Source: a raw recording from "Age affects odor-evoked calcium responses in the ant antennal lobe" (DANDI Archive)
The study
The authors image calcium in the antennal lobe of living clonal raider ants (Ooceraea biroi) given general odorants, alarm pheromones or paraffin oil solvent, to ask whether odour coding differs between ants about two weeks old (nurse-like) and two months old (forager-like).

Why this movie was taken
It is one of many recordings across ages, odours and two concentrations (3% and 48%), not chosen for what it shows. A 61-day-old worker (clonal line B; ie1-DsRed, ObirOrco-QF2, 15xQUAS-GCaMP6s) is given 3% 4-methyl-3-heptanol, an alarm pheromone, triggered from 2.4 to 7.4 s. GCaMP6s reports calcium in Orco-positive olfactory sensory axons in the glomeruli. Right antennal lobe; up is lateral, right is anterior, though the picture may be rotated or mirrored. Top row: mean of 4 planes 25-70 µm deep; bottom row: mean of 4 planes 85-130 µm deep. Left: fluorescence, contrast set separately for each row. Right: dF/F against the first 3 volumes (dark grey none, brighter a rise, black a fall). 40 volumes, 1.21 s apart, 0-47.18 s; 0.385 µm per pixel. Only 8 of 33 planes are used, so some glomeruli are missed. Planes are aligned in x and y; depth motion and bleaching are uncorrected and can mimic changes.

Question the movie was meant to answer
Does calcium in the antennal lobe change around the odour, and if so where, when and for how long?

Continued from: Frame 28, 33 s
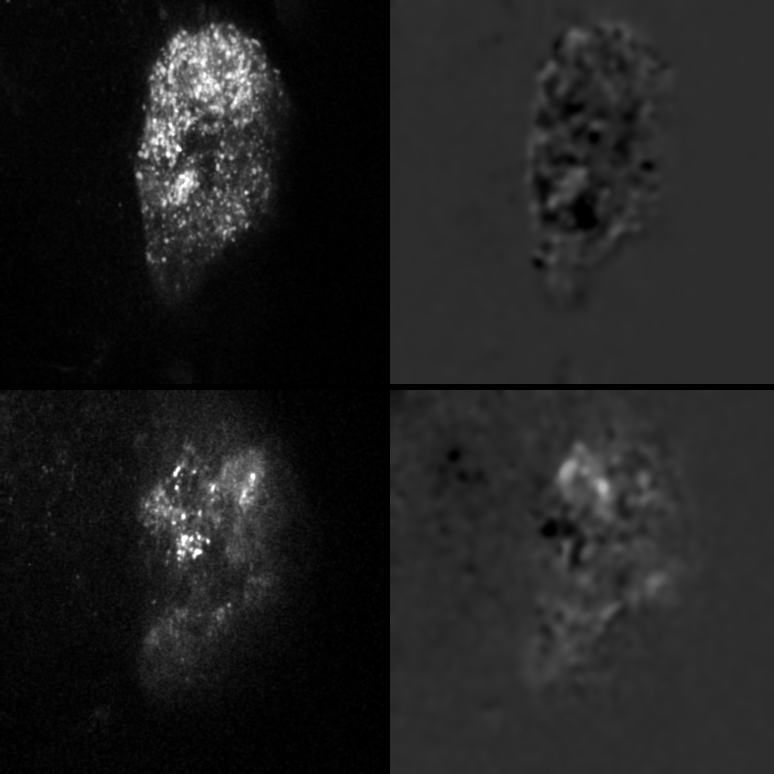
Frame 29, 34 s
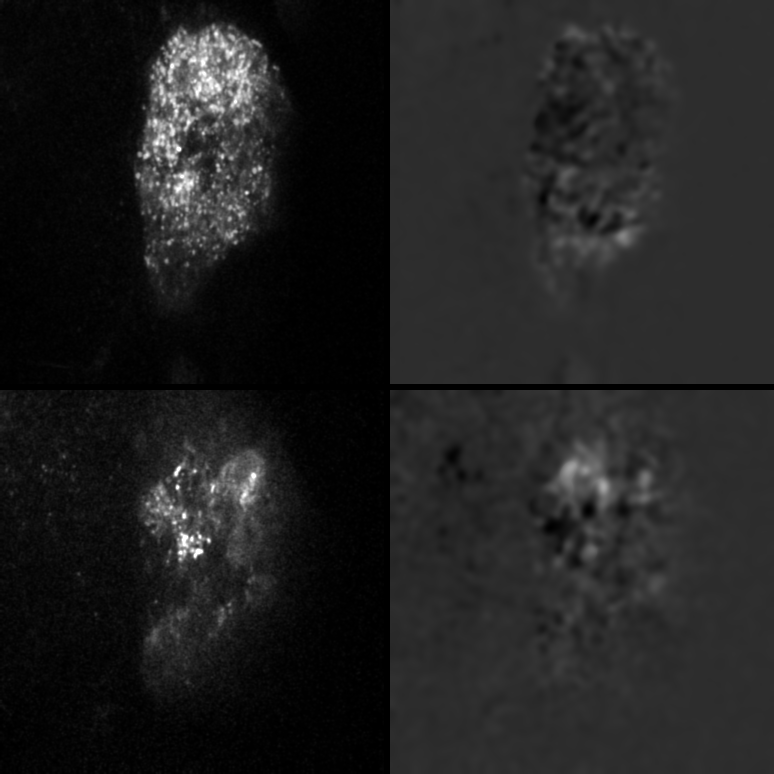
The lobe has probably moved again, putting different sensory axons into the imaged planes about 27 s after the valve closed. Within one volume the large superficial falls around the posterior-central terminal cluster break up and that cluster changes from an elongated to a more compact shape, while rises line the medial-anterior border, strongest at its anterior end. Calcium entry into one glomerulus's terminals would not rearrange both depths like this.

In the deep innervation, the anterior-medial glomerulus dims to about 30% above baseline as the tissue around it dims too, and the medial rise sinks into mottle, so part of this drop is probably alignment. The lateral-posterior patch persists but fills in and loses its ring shape, and a small rise strengthens beside the lateral-anterior glomerulus, where better alignment of its terminals is more likely than late calcium entry. Since the patch and the anterior-medial rise no longer simply alternate, tilt is at most part of the movement.

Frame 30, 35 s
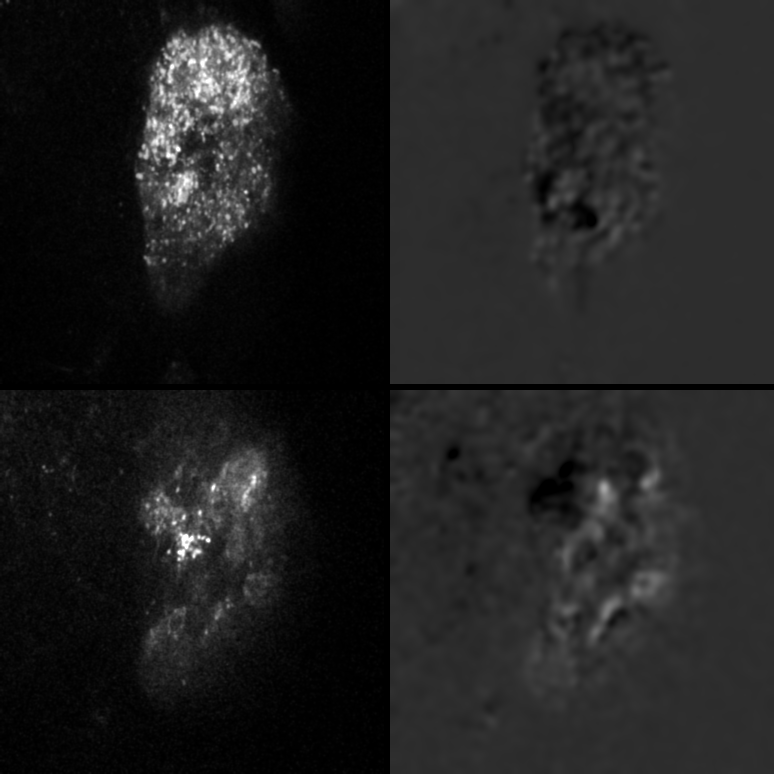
The lobe has probably made a quick shift opposite to its displaced state, about 28 s after the valve closed, bringing much of the deep anatomy closer to its starting arrangement. In one volume the lateral-posterior rise vanishes except for its anterior spot, and a strong fall occupies its posterior part, just where the elongated axon puncta drop out of the raw fluorescence. Meanwhile the central cluster's fall largely disappears. Calcium clearing could return terminals to baseline, but is unlikely to take them this far below it, so the posterior part has probably moved slightly past its starting depth.

The anterior-medial glomerulus is the exception: with its surroundings closer to their original alignment, its terminals are still about 60% above baseline and form a sharp ring. A glomerulus that was bright only because it had been displaced should have dimmed here, so this supports sustained calcium in its sensory axons. More medially, a streak flanked by a fall follows a row of puncta, and such paired edges suggest displaced axons. The superficial falls also contract around the posterior-central cluster.

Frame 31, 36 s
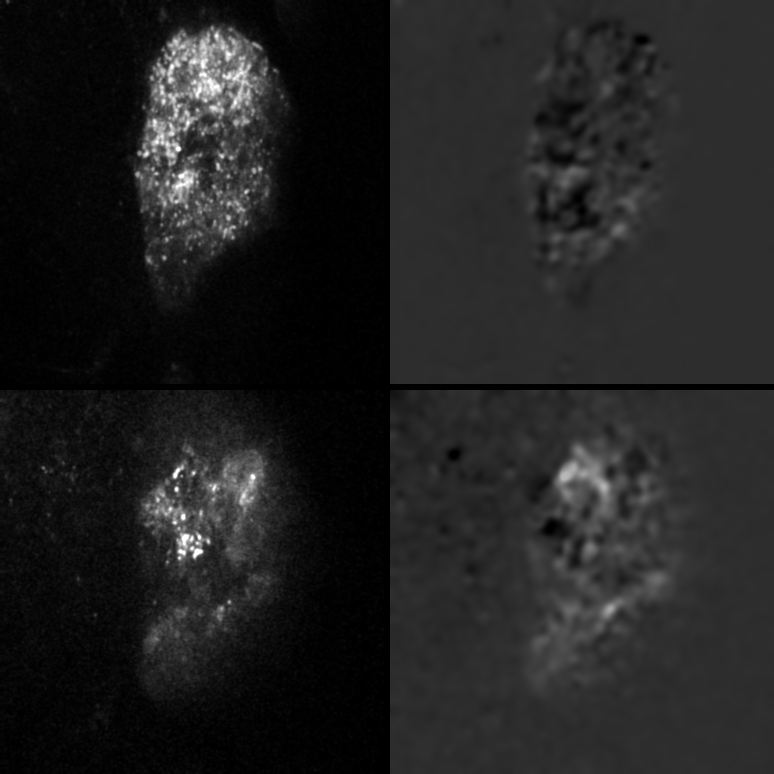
The lobe has probably swung back from its brief excursion, returning the lateral-posterior sensory axons to the imaged planes about 29 s after the valve closed. In one volume their deep fall becomes an arched, ring-like rise, and the elongated puncta missing at 35 s reappear in the raw fluorescence. A spontaneous calcium burst could brighten these terminals this quickly, but reversal from well below baseline, as recognisable axon bundles return, fits displacement better.

The anterior-medial glomerulus loses its sharp ring, so the ring shape probably depended on alignment, but its terminals remain about 60% above baseline. Its level therefore survives both the excursion and the return, as sustained calcium should. The medial territory gains a diffuse rise with a brighter band along its lateral edge, while falls reappear beside the central cluster and the superficial falls spread again. Slow drift, with the excursion sitting on top of it, could explain that medial rise.

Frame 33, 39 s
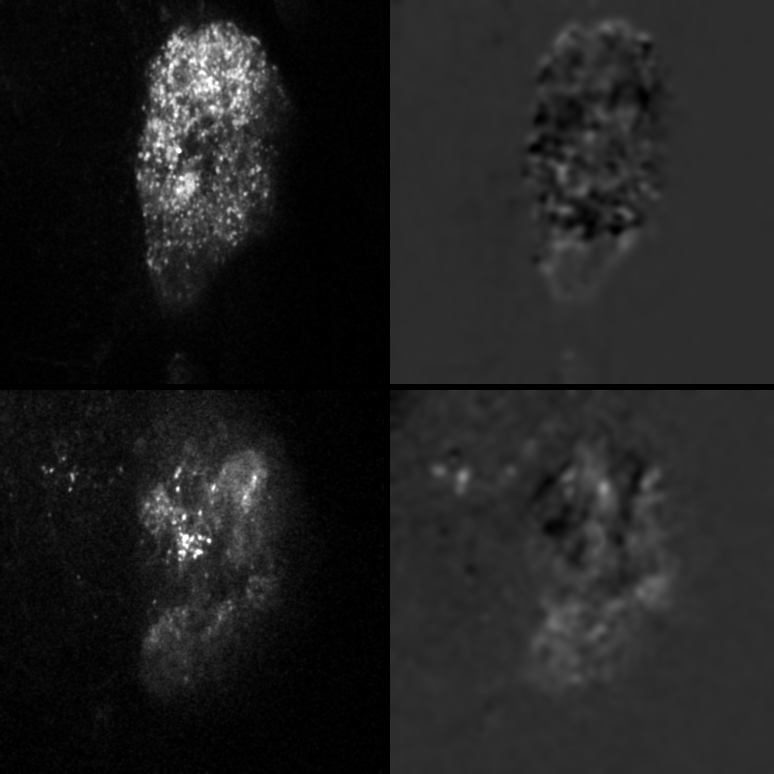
The lobe has probably made another excursion, about 31 s after the valve closed, in the same direction as at 35 s but smaller. At 38 s the deep lateral-posterior axons were still in view, with a strong rise beside a deepened central fall. One volume later that rise collapses to its anterior spot and the elongated puncta dim. Calcium clearance in those axons alone would not also shrink the central fall and rearrange the lateral-anterior innervation into paired rises and falls.

Through this swing the anterior-medial glomerulus stays about 45–55% above baseline and its patch becomes rounder. It is again bright when the deep anatomy lies close to its starting arrangement, which favours lasting calcium over displacement.

In the superficial planes, rises now trace both the lateral and medial borders around internal falls, so the lobe's imaged cross-section has probably stretched or widened, which no set of tuned glomeruli would mimic. Puncta of unknown identity behind the lobe also brighten. The medial territory's diffuse rise survives the swing; slow drift or weak, prolonged calcium entry could explain it, but its broad, late form does not support pheromone tuning.

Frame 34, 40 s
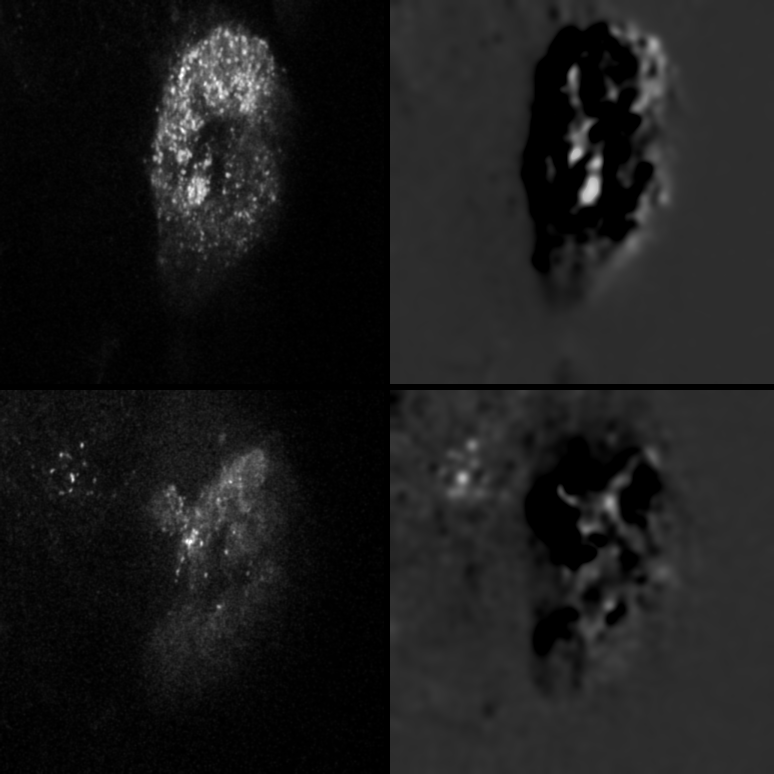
The antennal lobe has made by far its largest movement, about 33 s after the valve closed, carrying many sensory axons out of the imaged planes. In one volume, superficial falls fill the posterior and central lobe while rises line its anterior border, as expected if the tissue slid forward. The raw innervation also changes: a dark core opens inside a rim of terminals, and the posterior-central cluster becomes compact.

In the deep planes, most of the bright central puncta vanish, the medial glomeruli fade to haze, and the rise there gives way to a posterior fall. Both depths look like sections through deeper tissue, so the lobe has probably risen toward the objective, perhaps because the ant contracted head muscles. Inhibition or calcium clearance could dim terminals, but would not redraw the lobe's anatomy.

The bright streaks between the falls are therefore probably displaced axons, not pheromone-tuned glomeruli. The puncta behind the lobe also rearrange, supporting movement of the wider tissue.

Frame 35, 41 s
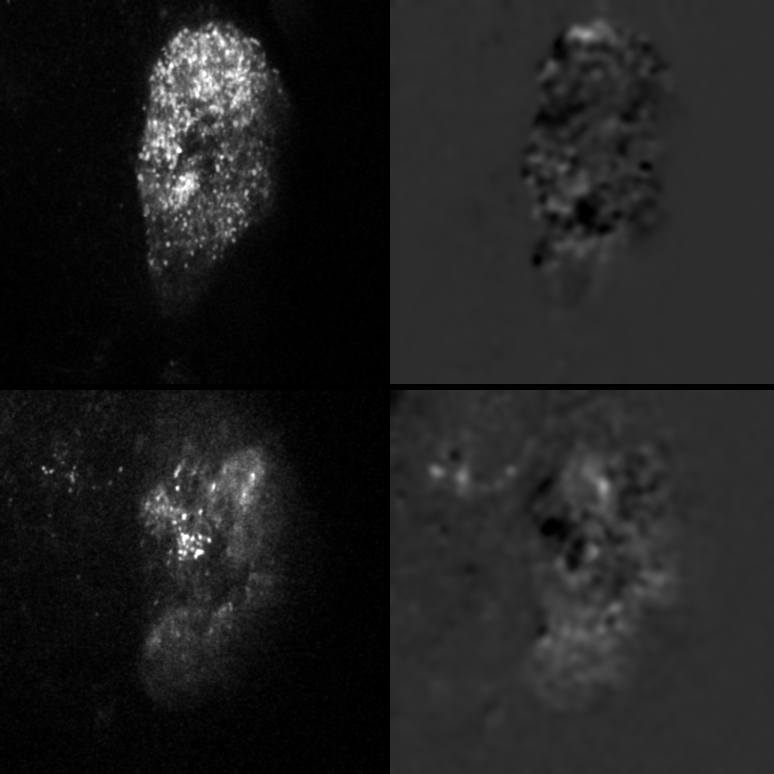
The lobe has mostly recovered from its large excursion within one volume, about 34 s after the valve closed, bringing the original sensory axons back into the imaged planes. In the superficial planes, speckled terminals refill the dark core and the deep falls shrink to mottle. In the deep planes, the central puncta, the elongated lateral-posterior puncta and the rounded medial outline all reappear. Rapid recovery of the anatomy along with the signal argues against widespread inhibition or bleaching at 40 s and fits a brief, reversible muscle-driven displacement. The anterior-medial glomerulus returns with it, still about 45% above baseline, so its slow calcium signal has apparently outlasted the excursion.

Realignment is incomplete. The superficial lobe keeps a rise at its lateral tip and a small medial fall, while the deep lateral-posterior patch rises again, strongest at its anterior spot, beside falls in the central cluster. The puncta behind the lobe now form a different row. The medial territory's diffuse rise also returns, probably reflecting slow drift; weak prolonged calcium entry remains possible, but unlike the anterior-medial rise it has no clear link to the pheromone.

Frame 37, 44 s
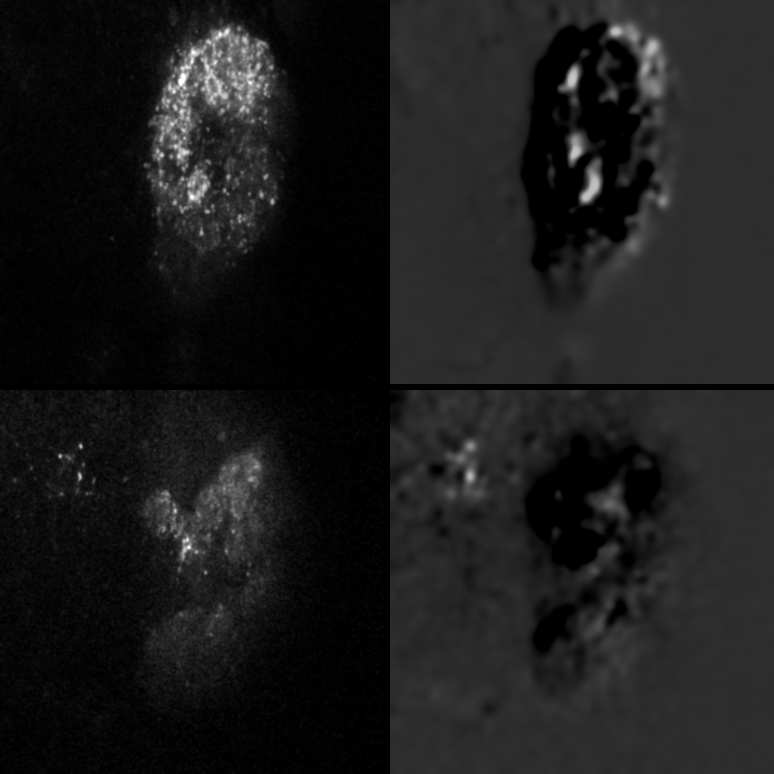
The antennal lobe has probably lurched again, about 36 s after the valve closed, carrying its sensory axons away from the imaged planes much as at 40 s. It did not slide there gradually: at 42 s the deep lateral-posterior patch was filling out beside a deeper central fall, the familiar displaced state, and the anterior-medial glomerulus was still about 42% above baseline. One volume later the lobe jumps the other way. The superficial dark core and compact posterior-central cluster return, with rises along the anterior border. Deeper, most central puncta and the elongated lateral-posterior puncta vanish, leaving two rounded lateral territories with a gap between them.

Recurrence of the same altered anatomy supports repeated, reversible displacement, perhaps by muscle, over inhibition of the axons. The small rise between the deep falls is therefore probably tissue newly in view. The medial territory turns from a rise to a posterior fall as its outline blurs, which weakens the idea of prolonged calcium entry there. The anterior-medial signal drops to near baseline in the same volume, probably because its terminals leave the imaged planes, so their calcium cannot be judged at this moment.

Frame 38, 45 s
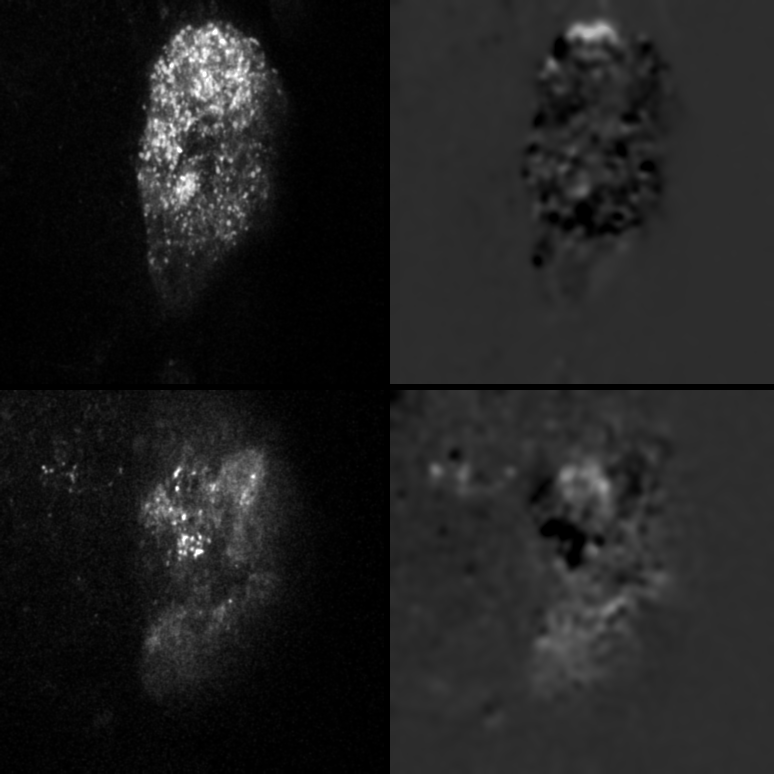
The antennal lobe has sprung back within one volume, about 37 s after the valve closed, returning its sensory axons to nearly the alignment seen at 41 s. In the superficial planes, speckled terminals refill the dark core and the deep falls shrink to mottle, leaving a rise mainly at the lateral tip, where the lobe probably now reaches past its baseline outline. Deeper, the central and elongated lateral-posterior puncta reappear, and the gap between the two lateral territories closes.

The anterior-medial glomerulus comes back into view still about 40% above baseline, so its terminals appear to have kept some calcium while out of the planes. The lateral-posterior patch returns as a broad, ring-like rise beside the central fall, and the medial territory regains its diffuse rise with a brighter lateral edge. Synchronous calcium entry into these axons could brighten them, but would not rebuild the anatomy at both depths or rearrange the puncta behind the lobe. Recovery to a similar, incompletely realigned state suggests brief, probably muscle-driven lurches from a displaced position, so these two late rises do not indicate pheromone tuning.

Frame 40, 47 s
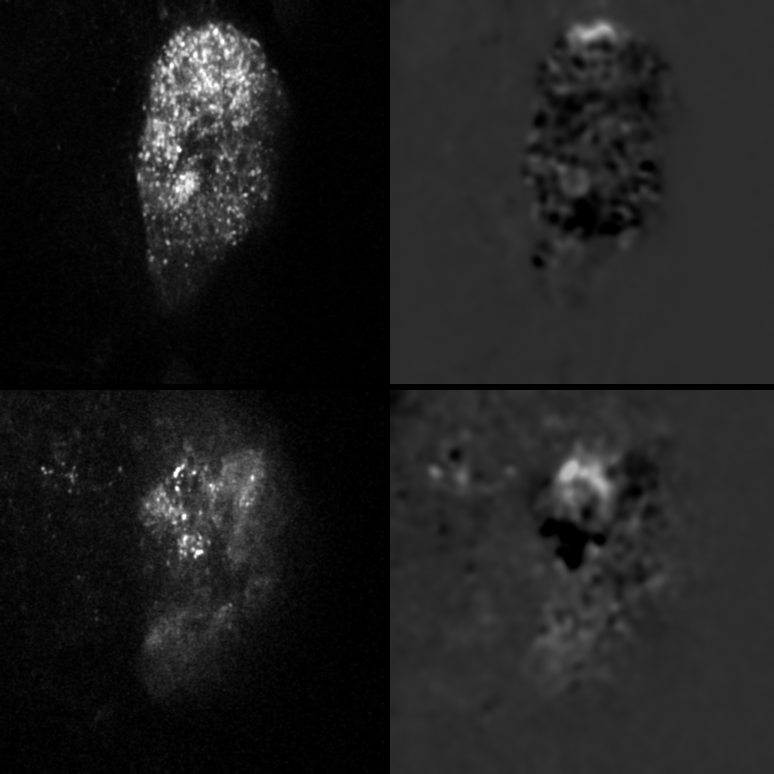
The sensory axons end the recording displaced but comparatively steady, with no new lurch about 40 s after the valve closed. The deep lateral-posterior patch brightens at 46 s and holds at 47 s as an arch over a dimmer centre, strongest where the elongated puncta sharpen in the raw fluorescence. The central fall persists beside it, while the medial rise and its lateral band fade over both volumes. Spontaneous calcium entry into the lateral-posterior terminals is possible, but similar combinations have accompanied earlier shifts, so a small tilt or settling is likelier. The superficial lateral-tip rise and medial falls barely change, consistent with a lasting offset from baseline.

The anterior-medial glomerulus has declined to about 27% above baseline, from about 70% at its peak near 20 s. Its sensory axons gave the one compact, sustained rise that fits the pheromone: it began at 8 s, built over about 10 s and has not quite ended. Movement distorts its size and decay, and a weaker response elsewhere could be hidden or unsampled.

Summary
In the ant antennal lobe, sensory axons carry odour signals from the antenna into glomeruli, where calcium entering their terminals drives transmitter release onto projection neurons and local interneurons. GCaMP6s reports that presynaptic calcium. Here the terminals filled the superficial lobe densely and the deeper lobe patchily. Weak changes along the deep medial edge were already present before the odour. During most of the pulse (2.4–7.4 s) only weak, shifting changes appeared. From 8 s, one deep anterior-medial glomerulus rose about 30%, reached 60–70% between 13 and 21 s, and then stayed about 30–60% above baseline to 39 s, ending near 27% at 47 s. A lateral-posterior patch, rising from 6–7 s, came and went many times, usually with a fall in the central cluster and changes in the visible axon puncta, so tissue displacement is its likeliest cause. At 40 and 44 s the lobe's visible anatomy changed abruptly at both depths, then recovered within a volume.

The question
Probably yes. Calcium most likely rose in the sensory axons of one deep anterior-medial glomerulus, about 8 µm across in these planes, starting at 8 s (about 6 s after the trigger and 1 s after the valve closed), peaking near 20 s and lasting more than 30 s. The rise stayed in place, exceeded its surroundings, and persisted at 35 and 39 s, when the deep anatomy lay close to its starting arrangement. The same glomerulus rose from 8 s in another pheromone trial on this ant, and one in a similar place did so in another 61-day-old ant; 3% ethanol gave no sustained rise there in this ant. A solvent trial was not compared. Depth motion makes the amplitude and duration approximate, and the glomerulus left view at 44 s. The lateral-posterior patch is not a convincing response: its brighter posterior part recurs without following the pulse, and its steadier anterior spot was not reproduced in the second trial. Other responses could be hidden or unsampled.

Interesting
1. The anterior-medial rise is slow and long. Odour travelling to the antenna could explain the lag, and lingering pheromone, prolonged firing or slow calcium removal the duration. I am fairly confident of the response, less so of the cause. An odour sensor at the antenna, with repeated pulses and solvent, would separate them.

2. The two late lurches could reflect contraction of head or antennal muscles, perhaps during arousal. I am fairly sure the tissue moved, but unsure why; over 30 s after the pulse, a pheromone link is speculative. Filming the antennae and mouthparts during pheromone and solvent trials would test it.

3. The lateral-posterior axons brighten repeatedly while the central cluster darkens. Movement is likelier, but spontaneous bursts could contribute. The central fall largely eases at 35 s, so bleaching alone does not explain it. Imaging all planes with a calcium-insensitive marker in the same axons, then tracking them in three dimensions, would separate these.

